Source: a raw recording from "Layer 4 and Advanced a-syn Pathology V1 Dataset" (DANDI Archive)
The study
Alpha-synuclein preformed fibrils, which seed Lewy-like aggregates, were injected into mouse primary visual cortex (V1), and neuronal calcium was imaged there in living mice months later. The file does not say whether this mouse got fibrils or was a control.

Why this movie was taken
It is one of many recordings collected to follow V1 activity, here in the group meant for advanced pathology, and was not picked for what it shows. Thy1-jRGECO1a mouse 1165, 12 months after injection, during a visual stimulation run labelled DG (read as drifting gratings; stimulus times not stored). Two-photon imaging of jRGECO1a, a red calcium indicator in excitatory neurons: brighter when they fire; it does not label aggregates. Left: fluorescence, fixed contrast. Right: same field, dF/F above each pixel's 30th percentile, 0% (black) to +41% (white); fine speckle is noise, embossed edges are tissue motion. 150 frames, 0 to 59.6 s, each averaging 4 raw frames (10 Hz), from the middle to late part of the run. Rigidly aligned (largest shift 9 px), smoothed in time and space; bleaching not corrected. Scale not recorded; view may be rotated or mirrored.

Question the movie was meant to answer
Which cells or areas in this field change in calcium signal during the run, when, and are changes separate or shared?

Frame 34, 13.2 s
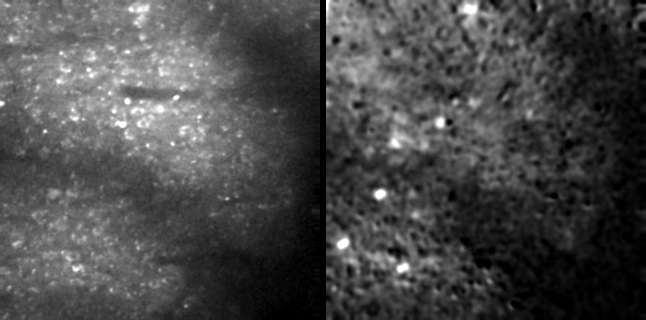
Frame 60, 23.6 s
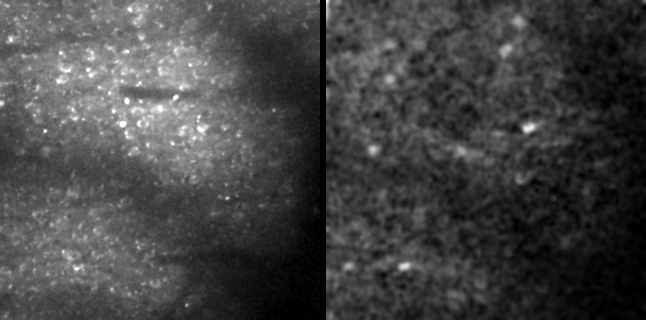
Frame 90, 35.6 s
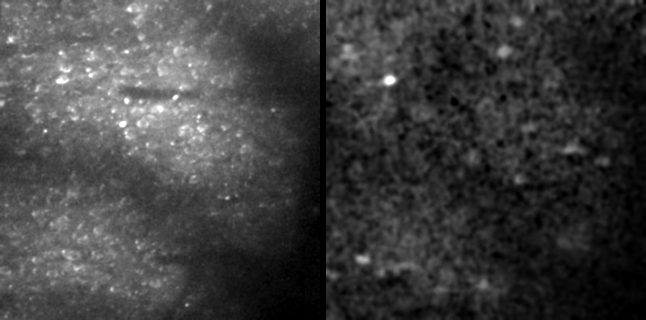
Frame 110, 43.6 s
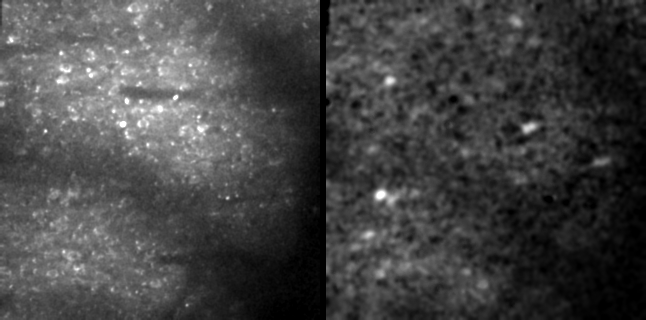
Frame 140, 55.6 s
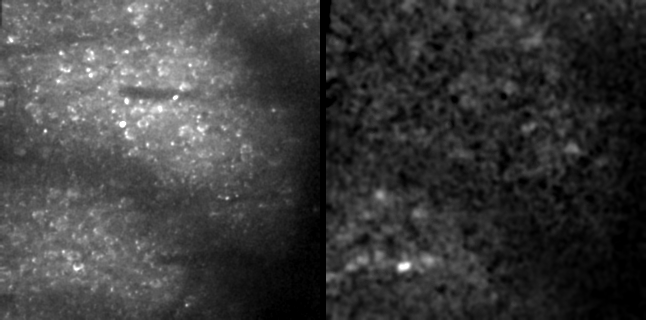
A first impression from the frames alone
A neuron that is repeatedly active between the shared 4 s rises and not during them. Seen: the same spot stands out at 6.8, 10.0, 16.8 and 45.6 s, and more faintly at 25.2, 30.4, 37.2, 42.4 and 54.4 s. With rises near multiples of 4 s, these fall about 0.8 to 2.8 s after a peak. The spot is not distinct in the sampled peaks at 4.0, 23.6, 35.6, 43.6 and 55.6 s, and it looks darker than its surroundings at 0.0 s. The notes caught only its bout near 54 s. Known: some visual neurons are suppressed by contrast or respond to stimulus offset. Inference: this cell may be driven by the blank phase or released from grating-evoked inhibition, so it would run in counter-phase to the population. Cautions: the tissue there is dim and near the field edge, where dF/F is noisy and slight displacement during rises could darken a small bright structure. Quiet frames also make cells easier to see.

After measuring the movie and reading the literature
A visual-cortex cell quiet when neighbours peak
In a mouse's visual cortex, one cell flared about eleven times in a minute, at irregular moments, but was not strongly active just after any of the 15 peaks of a brightening its neighbours shared every four seconds; chance is not fully excluded.

Two limits come first. Stimulus times are not stored, so the decisive test, aligning this cell to each grating, could not be run. And after correction for having sixty active spots to choose from, the unsubtracted signal is not significant (p=0.17), although the surround-subtracted one is (p=0.011).

This field of visual cortex brightens together about every four seconds. One soma-sized spot near the upper edge, beside a vessel shadow, keeps another schedule. It is real: plain fluorescence rises 15-40% in about eleven transients across the minute. The first reader found most of them.

The shared rhythm is 3.98 s long and scales with local brightness, which argues against leaking screen light. It is near 4 s in all four grating movies and missing from the spontaneous one, so it is probably the stimulus cycle.

The transients are not tightly timed (p=0.09). They peak 1.3 to 3.3 s after a shared peak, and four of ten fall on the rising flank of the next. So 'not during the rises' is too broad. What holds is narrower: between the shared peak and 0.8 s later, strong activity appears in 0 of 15 cycles, against 12 of 15 at other times; with a lower threshold, 2 of 15. Both halves of the clip agree.

Movement was the main technical worry. On average 136 steady bright spots do not change with the cycle, though single ones vary by 5% and up to 14%; this cell changes by 18%, beyond all of them. The dip survives in still frames, with tracking and without subtraction. Averaging four raw frames and smoothing in time would blur a quiet window, not create one. The clip covers 600 of 1,500 raw frames.

Other movies give limited support. Candidate spots, 60 examined in each, number four, one and none in three grating movies and none in the spontaneous one; a stricter count gives one, none and one, and none.

I put about 50% on an active neuron briefly suppressed around the population response, 25% on chance, 18% on drive at another stimulus phase and 7% on motion or background. Suppression as a mechanism is inferred. Suppressed cells are a known kind (established knowledge). The nearest paper I opened, PMC5030095, images V1 under gratings and grey screen but, in the passages read, treats locomotion. The record is silent, and nothing here can be tied to fibril pathology. This is one cell in one clip.

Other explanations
1. Chance timing of a spontaneously active cell, noticed because quiet frames make it conspicuous: about 25%. For: irregular intervals (2.4-9.2 s), event p=0.09, raw corrected p=0.17, only 12 informative cycles, window width chosen after seeing the trace. Against: subtracted corrected p=0.011, both halves agree.
2. Cell driven by the blank, by stimulus offset or at another stimulus phase: about 18%. For: activity clusters before the peak. Against: event peaks spread over 1.3-3.3 s after a peak, not one latency. Not separable without stimulus times.
3. Motion, focus shift or background subtraction: about 7%. For: sharpness falls at peaks, local shift reaches 2.4 px in bouts, and the subtracted result is stronger than the raw one. Against: static spots hold their contrast on average, tracked maximum and unsubtracted signal show the dip. Individual static spots vary by 5%, up to 14%.
4. Screen-light leakage: effectively excluded as cause of the shared rise, which scales with local brightness.

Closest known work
Nearest opened: PMC5030095 (matched passages only). Same: two-photon calcium signals of V1 excitatory cells under gratings and grey screen. Differs: the passages concern modulation by locomotion, not cells silenced by gratings. Left over: one cell with a quiet window after each shared peak, which is a modest single case and not a new phenomenon.
PMC8643497 (passages): in vivo cortical circuit dysfunction after striatal alpha-synuclein seeding; the matches were only references.
PMC6971207 (passages): V1 layer 4 responses to gratings and grey; mean responses to familiar stimuli fall to about zero or slightly below; no single cells in counter-phase in the passages.
PMC4338011 (passages): no suppressed class seen. PMC5289925 and PMC10727357: opened, no matching passage.
PMC6948932 and PMC3040721 were recalled as leads but are not in the open collection, so untested. That suppressed-by-contrast cells exist in the mouse visual system is established knowledge, not a result of these searches.

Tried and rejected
Against my reading: event vector strength p=0.09, gapped renewal p=0.115; autoregressive surrogates p=0.009 for 4 s amplitude of any phase but 0.076 for a strictly antiphase component, so 'counter-phase' is weaker than 'avoids a window'; raw p after correction for 60 spots 0.17; at a lower threshold 2 of 15 windows contain activity; 1 of 15 shared peaks is followed by a rebound within 1.2 s (15.6 s, movie frame 43 event). With phase free, other spots also have empty 3-bin windows: at least four in the main movie reach 0 frames, mainly consistent with spots driven by the stimulus at one phase (inference), so an empty window as such is not unusual; its position after the peak is.
Dropped: 4 ring-subtracted counter-phase spots in rec_16238675, weak or following the population in raw signal.
Processing: 4-frame averaging and 1-2-1 smoothing blur events over about 1 s, which would fill a quiet window, not make one, but shifts apparent times. The right panel's 30th-percentile dF/F can darken an inactive cell during a rise, so all numbers come from the left panel. The clip is 600 of 1,500 raw frames; the rest of the run was not seen. Out-of-focus signal cannot be fully removed in a single plane.

